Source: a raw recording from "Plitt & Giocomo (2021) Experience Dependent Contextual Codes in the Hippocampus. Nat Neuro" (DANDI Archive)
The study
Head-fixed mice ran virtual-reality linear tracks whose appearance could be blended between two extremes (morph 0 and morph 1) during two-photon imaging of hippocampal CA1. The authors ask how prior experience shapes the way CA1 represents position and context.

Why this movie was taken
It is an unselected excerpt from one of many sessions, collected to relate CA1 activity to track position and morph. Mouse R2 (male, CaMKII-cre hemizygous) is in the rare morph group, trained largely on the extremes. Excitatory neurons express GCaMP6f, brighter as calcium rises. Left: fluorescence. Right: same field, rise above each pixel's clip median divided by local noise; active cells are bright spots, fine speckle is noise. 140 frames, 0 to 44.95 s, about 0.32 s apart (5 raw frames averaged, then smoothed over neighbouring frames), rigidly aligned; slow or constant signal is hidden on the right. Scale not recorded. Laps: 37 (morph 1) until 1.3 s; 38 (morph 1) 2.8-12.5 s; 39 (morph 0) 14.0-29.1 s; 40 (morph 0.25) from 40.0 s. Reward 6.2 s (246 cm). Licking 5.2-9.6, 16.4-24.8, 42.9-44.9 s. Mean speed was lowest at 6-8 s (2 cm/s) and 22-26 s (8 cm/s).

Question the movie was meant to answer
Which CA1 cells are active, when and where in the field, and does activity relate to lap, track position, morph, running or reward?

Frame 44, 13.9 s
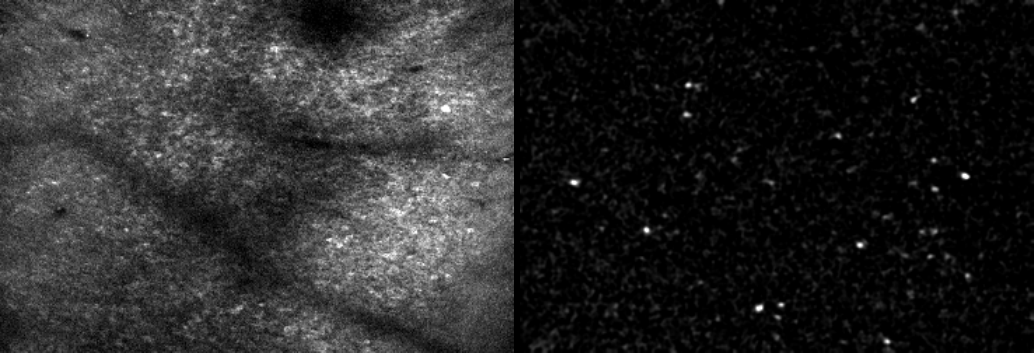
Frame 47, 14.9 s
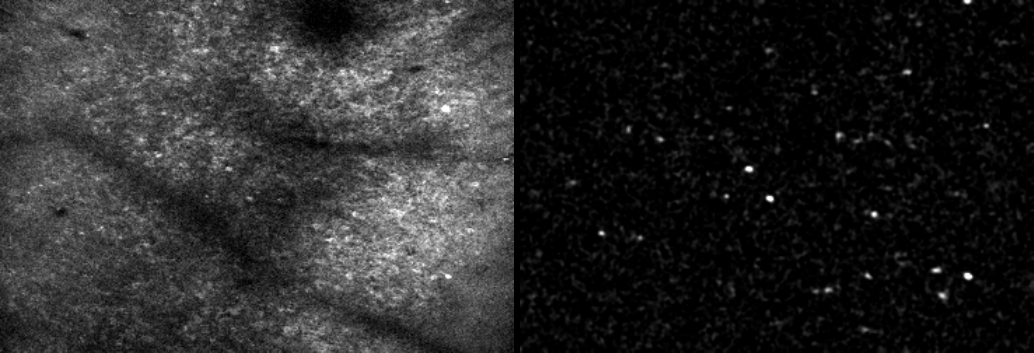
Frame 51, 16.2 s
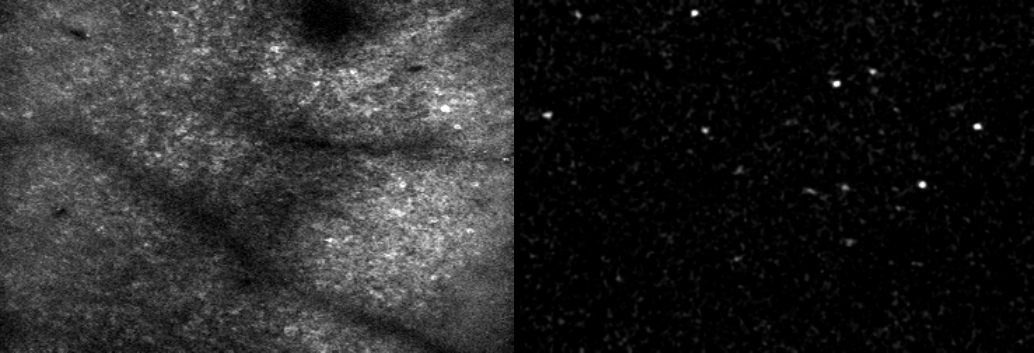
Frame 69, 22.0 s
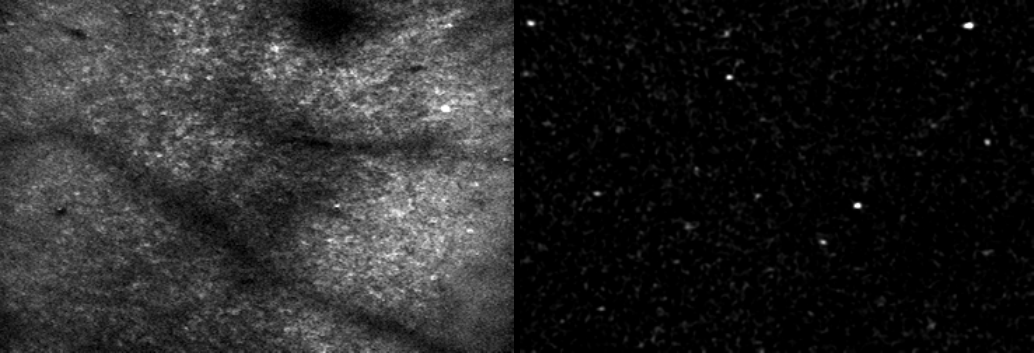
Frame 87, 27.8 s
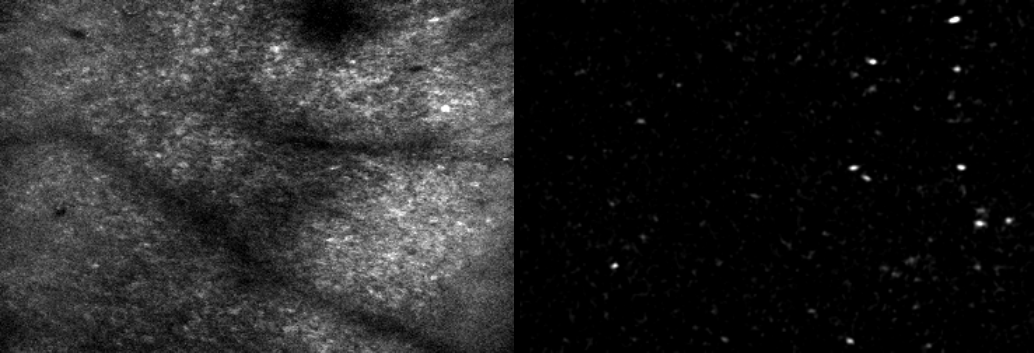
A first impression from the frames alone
A candidate 'between-laps' cell fires in gaps before two different tracks. Seen: the cell that fires at 33.3-36 s and peaks again at 39.5-40.1 s, in the gap before lap 40 (morph 0.25), is at the same site as one of the lower-edge pair at 13.6-13.9 s, just before lap 39 (morph 0). The other member of that pair is the one shared with the 2.3-3.2 s gap. I do not see the site on in the shown mid-lap frames. This qualifies the notes' claim that the gap after morph 0 shares nothing with the earlier gaps. Inference: the cell may code the inter-lap state, anticipation of the next track, or loss of track cues, independently of which morph came before. Place fields on the track do not explain it.

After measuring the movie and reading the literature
A CA1 cell seen active only around lap gaps
One mouse hippocampal cell lit up in the pauses between virtual-reality laps, shortly before the next lap, and stayed quiet in mid-lap, but with three pauses and 387 sites to choose from this could still be chance.

The tests that would establish a between-lap cell come first, because they did not do so. Repetition over the session cannot be checked: the excerpt holds three gaps. Within it, the number of sites active in the long gap plus an earlier one, and never mid-lap, is 4 with 3.9 expected by chance. Activity in all three gaps singles out this one cell of 387, but only if the first 0.8 s of each lap is excused, and with p of 0.02-0.085 at thresholds 30-35, chosen after the fact. Chance therefore remains a serious rival.

What is seen is nonetheless sound. One small spot near the lower edge brightens at 13.6-13.9 s, strongly at 33.3-37.2 s and strongly at 39.1-40.4 s, at the same pixels and with the same footprint. A weak fourth event at 2.3-2.6 s, missed by the reader, puts it in 3 of 3 gaps; only 0.8% of random positions show as much there. In 89 mid-lap frames, 25 of them fast, it never leaves noise. Two neighbours, not one, are shared with the first gap.

What it follows is partly constrained. In the long gap the cell stays flat past the time and distance since lap end at which it fired in the short gaps, then fires within half a second of the next start. In all three gaps an event lies about 25-35 cm before the start. A place field in an approach zone would do this, and the same laboratory's later task has a gray 50-cm tunnel there with identified place cells. That the 2021 task had one is inference, since its paper was unreadable. The event at 33.3-37.2 s, about 430 cm before the start, is not explained by such a field.

Could the processing have made this? Averaging five frames and smoothing over three spread each event by about 0.3 s, so the last event's spill into lap 40, and the exact lead before each start, are uncertain. The right panel hides constant activity, but the left-panel trace shows the same events. Rigid alignment moved frames by at most 1.2 px. Excerpting is the main hazard: three gaps cannot show reliability.

Between-lap activity as such is ordinary here: in mouse R3, 20 of 294 sites recur before three starts, all of the same morph; it was found in 1 of 4 other lap movies. In this movie gaps 1 and 2 share a pattern (0.75), and the gap before lap 40 does not (0.01, 0.06). Morph, reward and gap length all differ there, so no cause can be assigned. The observation is confirmed; whether the cell codes the gap, an approach zone or nothing between laps cannot be told.

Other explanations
1. Sparse irregular firing that missed mid-lap by chance, picked from 387 sites. For: gap 3 plus an earlier gap, 4 sites observed and 3.9 expected; the all-three-gaps count is 1 against 0.085 expected (p 0.085) at threshold 30, 0.02 (p 0.02) at 35, and fails at 40 and above; earlier runs of this test gave 0.045 independent and 0.008 joint. Against: three of four events come just before a start. 35%.
2. General off-track state cell, as first proposed. For: it is the only reading that takes in the 33-37 s event. Against: silent at 29.4-33.0 s and 37.8-38.5 s in the same gap. 17%.
3. Time or distance since lap end or reward. Against: no event at the matched time or distance in the long gap. 4%.
4. Running speed. Against: 0 of 25 fast in-lap frames. 2%.
5. Motion, focus or merged neighbours. Against: 1-px agreement, matching footprints, zero shift, slow decay, neighbours resolved. 2%.
6. Anticipation of one particular coming track. Against: coming morphs were 1, 0 and 0.25. 2%.

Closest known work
Nearest: PMC12229899 (Sosa, Plitt, Giocomo 2025; passages read). Same: laboratory, CA1 two-photon imaging, virtual linear tracks, a between-lap period with longer delays after missed rewards; place cells re-identified in the 50-cm gray tunnel and the pause; a subset of track-anchored cells kept across environments. Differs: moved rewards, GCaMP7f, no morphs. Left as new: only one cell's possible reuse before differently morphed tracks, unproven.
PMC10120768 (passages read). Same: environments joined by a common tunnel; cells near it drove a correlation across environments. Differs: that correlation was in retrosplenial cortex (0.24); CA1 was uncorrelated (0.01); no gap between laps.
PMC10712950 (passages read). Same: hippocampal firing tied to time or distance from an event. Differs: rats on a treadmill, measured from run start.
PMC12229891, PMC9076532, PMC9452297 (passages read): goal-referenced cells, engagement gating, Fos ensembles; no between-lap cells in those passages.

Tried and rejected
- Different cells at 13.9 and 33-40 s: rejected.
- Speed, motion, repeated frames: rejected.
- Return of the short-gap population pattern in the long gap: template correlation at most 0.05.
- Gap-locked sites in excess of chance: not robust. 'Gap 3 plus an earlier gap' is never above chance at any threshold or exclusion (p 0.135-1.0). 'All three gaps' includes this cell only with 0.8 s excused and thresholds of 20-35.
- My earlier statement that the cell passes only at thresholds of 30 or lower was wrong: it also passes at 35.
- Pre-start sharing in this movie: 2 sites against 0.4 expected at threshold 30, none at 60.
- A first script failed and gave no result. Most searches were off-topic.

